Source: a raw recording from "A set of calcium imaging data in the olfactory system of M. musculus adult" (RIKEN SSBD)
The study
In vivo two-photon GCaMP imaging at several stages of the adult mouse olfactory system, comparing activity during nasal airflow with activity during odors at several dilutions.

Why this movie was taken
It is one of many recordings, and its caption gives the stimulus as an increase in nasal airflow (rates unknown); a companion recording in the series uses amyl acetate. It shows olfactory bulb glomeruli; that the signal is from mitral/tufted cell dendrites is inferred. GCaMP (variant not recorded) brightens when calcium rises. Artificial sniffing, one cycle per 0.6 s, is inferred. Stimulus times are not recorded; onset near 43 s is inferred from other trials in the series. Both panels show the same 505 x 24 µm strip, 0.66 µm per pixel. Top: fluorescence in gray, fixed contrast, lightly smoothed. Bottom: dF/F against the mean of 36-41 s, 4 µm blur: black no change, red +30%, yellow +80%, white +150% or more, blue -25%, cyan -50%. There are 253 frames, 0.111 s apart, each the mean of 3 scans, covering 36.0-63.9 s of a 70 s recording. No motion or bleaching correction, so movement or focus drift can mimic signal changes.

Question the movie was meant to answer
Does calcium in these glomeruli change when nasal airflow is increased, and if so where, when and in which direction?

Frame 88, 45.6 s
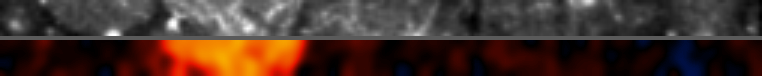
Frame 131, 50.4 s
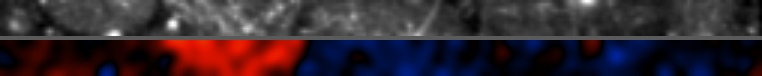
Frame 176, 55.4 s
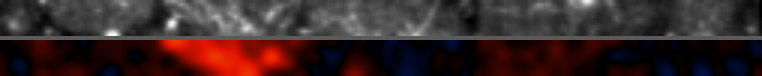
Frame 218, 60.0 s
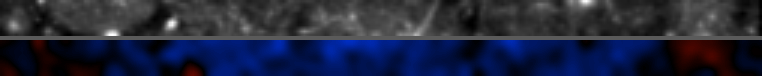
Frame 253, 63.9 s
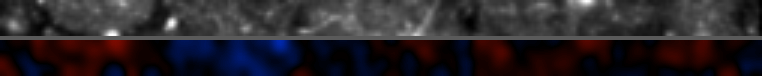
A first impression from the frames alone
The late undershoot fills the activated glomerulus and appears to scale with how strongly each part responded. Seen: by 61.5-63.9 s the negative signal is largely confined to the fibre-rich glomerulus, with edges close to those of the +100% response. In the kymograph, the deeper-responding end of the sampled line later goes clearly negative, while the weakly responding end by the oblique border stays near baseline for longer (about 56.5-60 s). Notes: the mean sinks from about -7% to about -11% after the response has ended, while the neighbours recover. Established: activity can be followed by Na/K-pump or K-channel hyperpolarization, or by GABAergic inhibition. Inference: a local, activity-dependent after-effect is likelier than strip-wide drift. A slow deepening also fits poorly with bleaching that happened only during the bright period. The caveat is that calcium-bound GCaMP absorbs more light and could bleach in the same footprint, masked at first by residual calcium.

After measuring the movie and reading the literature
An activated glomerulus goes quiet after its stimulus
After about 12 seconds of strong excitation by increased airflow or by an odor, one smell-processing unit in one mouse's olfactory bulb (one recording of each) dropped below its starting brightness for at least 7 seconds and lost about half of its sniff-by-sniff flicker, which suggests, but does not prove, that its background activity was temporarily suppressed.

What cannot be tested comes first: there is no calcium-independent channel, no recovery period, no laser control and no second animal. Everything below concerns one glomerulus in two trials.

In this strip one glomerulus full of bright fibres responds strongly to increased nasal airflow, and afterwards becomes darker than at the start. That is real: +71% early in the response, -8% at 57 s, -11% by 62-64 s. Neighbours dip too at first, one by -10%, but on average recover to about -5% while this one sinks further. Registration does not remove it. The amyl acetate trial repeats it more cleanly: +106%, then a flat -15% plateau with the same outline (r = 0.94) and little change nearby. So 2 of 2 sustained responses were followed by an undershoot. A third strong but brief excitation, in another glomerulus, was not followed by a lasting one.

The claim that depth follows local response strength is not specifically supported. In relative terms the correlation inside the responding core is modest in the blurred panel and near zero in registered gray. In absolute fluorescence it is strong, but brightness before the stimulus predicts it better and leaves response little to add. Where the tissue fluctuated before the stimulus, measured in the other trial, still predicts depth after brightness is controlled.

The most informative result is the sniff rhythm. Its amplitude in this glomerulus falls to 0.52 and 0.40 of baseline, while mean brightness falls only to 0.91 and 0.85 (0.81 and 0.70 black-subtracted). It is not phase jitter, and it exceeds the change in all four other regions in both trials, though narrowly for one neighbour after airflow. Bleaching, shading or acidification should cut mean and rhythm alike, unless 35-70% of the brightness is unaffected background. Estimates from the whole window (60-69%) would allow that; estimates inside the core (27% or less) would not. Matching baselines across trials argue against lasting loss, but trial order is unknown.

I therefore put about 72% on a real fall in this glomerulus's activity for at least 7 s. The cause, whether adapted sensory input, local inhibition or an intrinsic after-effect, is untested. Suppression after strong excitation is a familiar kind of event (background knowledge). The nearest paper opened, PMC13116878, shows airflow-dependent basal activity in glomeruli, but no seconds-long undershoot in the passages read. The likely source paper was not accessible and may plot it.

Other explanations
1. Bleaching of calcium-bound GCaMP (about 13%). For: same footprint, flat plateau after odor, near-uniform fractional loss, background could be large. Against: modulation 0.40-0.52 against mean 0.70-0.91; core background estimate too small to rescue it; cross-trial baselines match, though trial order and interval are unknown and dye could be replenished. 
2. Blood-volume shading or activity-dependent acidification of GCaMP (about 7%). Right place and time; expected to be roughly multiplicative, so it meets the same objection and the same background loophole. 
3. Strip-wide fall in airflow drive or illumination (about 5% for the late residue). It plausibly explains the early dip after airflow, when N1 and N2 fall and N1 loses modulation, then partly recover; after odor neighbours barely change. 
4. Focus or lateral drift (about 3%). At most 0.4 native px; registration changes nothing; the odor trial moves less yet undershoots more. Axial focus change was not measured. 
5. A less steep indicator at low calcium could exaggerate the modulation loss; this presupposes a calcium fall, so it weakens 'silenced' to 'reduced'.

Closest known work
Nearest opened: PMC13116878 (passages read): a stable glomerulus-specific basal activity map in awake mouse bulb, driven partly by airflow; nostril plugging lowers it. Same: glomeruli carry airflow-dependent tonic calcium that can fall. Differs: minutes to hours, Twitch-2B ratio, no seconds-long undershoot after a response in the passages read. Left as new: only the seconds-long fall with loss of sniff modulation, in one glomerulus. 
PMC4585128 (passages read; abstract): M/T output reduced after 30 s of odor; title attributes habituation to reduced peripheral input. Differs: later evoked responses rather than baseline; wide-field GCaMP2; bleach-corrected. 
PMC3610170 (passages): M/T GCaMP2 time courses; offset effects described through sniffing. 
PMC6175855 (passages): optogenetically driven glomerulus, signal ends almost immediately; no undershoot in passages read. 
PMC11908152 (passages): M/T glomerular suppression, during odor as far as read. 
PMC8127944 (passages): plume responses; correlation analysis leaves out onset and offset. 
PMC4219419, PMC3027679 (keyword searches within the paper): no match. 
PMC5179112 (abstract only): within-breath inhibition after respiratory M/T bursts.

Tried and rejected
Could processing produce it? The panel is a 4 um-blurred dF/F with offset not subtracted, scans averaged in threes, and the excerpt starts at 36 s. The undershoot and modulation loss are also in the gray panel (r 0.976-0.992 with the decoded panel; changes about 1.9 times larger; same modulation ratios). Averaging (0.111 s frames, 0.6 s cycle) is constant through the movie, so it cannot create the before/after difference (inference). Blur does inflate pixel correlations and footprint agreement, so I give no p-values for them; only 7 s of baseline and 7 s afterwards exist. No duplicated frames, few clipped pixels. First registration run failed on a software argument; redone. 
Revised after checking: my earlier statement that scaling simply vanishes was too strong. It is near zero in registered gray dF/F but strong in absolute fluorescence, where baseline brightness explains it. The tonic-map result weakens but survives the brightness control. The background needed to rescue bleaching was calculated and compared with intercept estimates. Rejected: motion as the cause; whole-strip scaling; phase jitter.

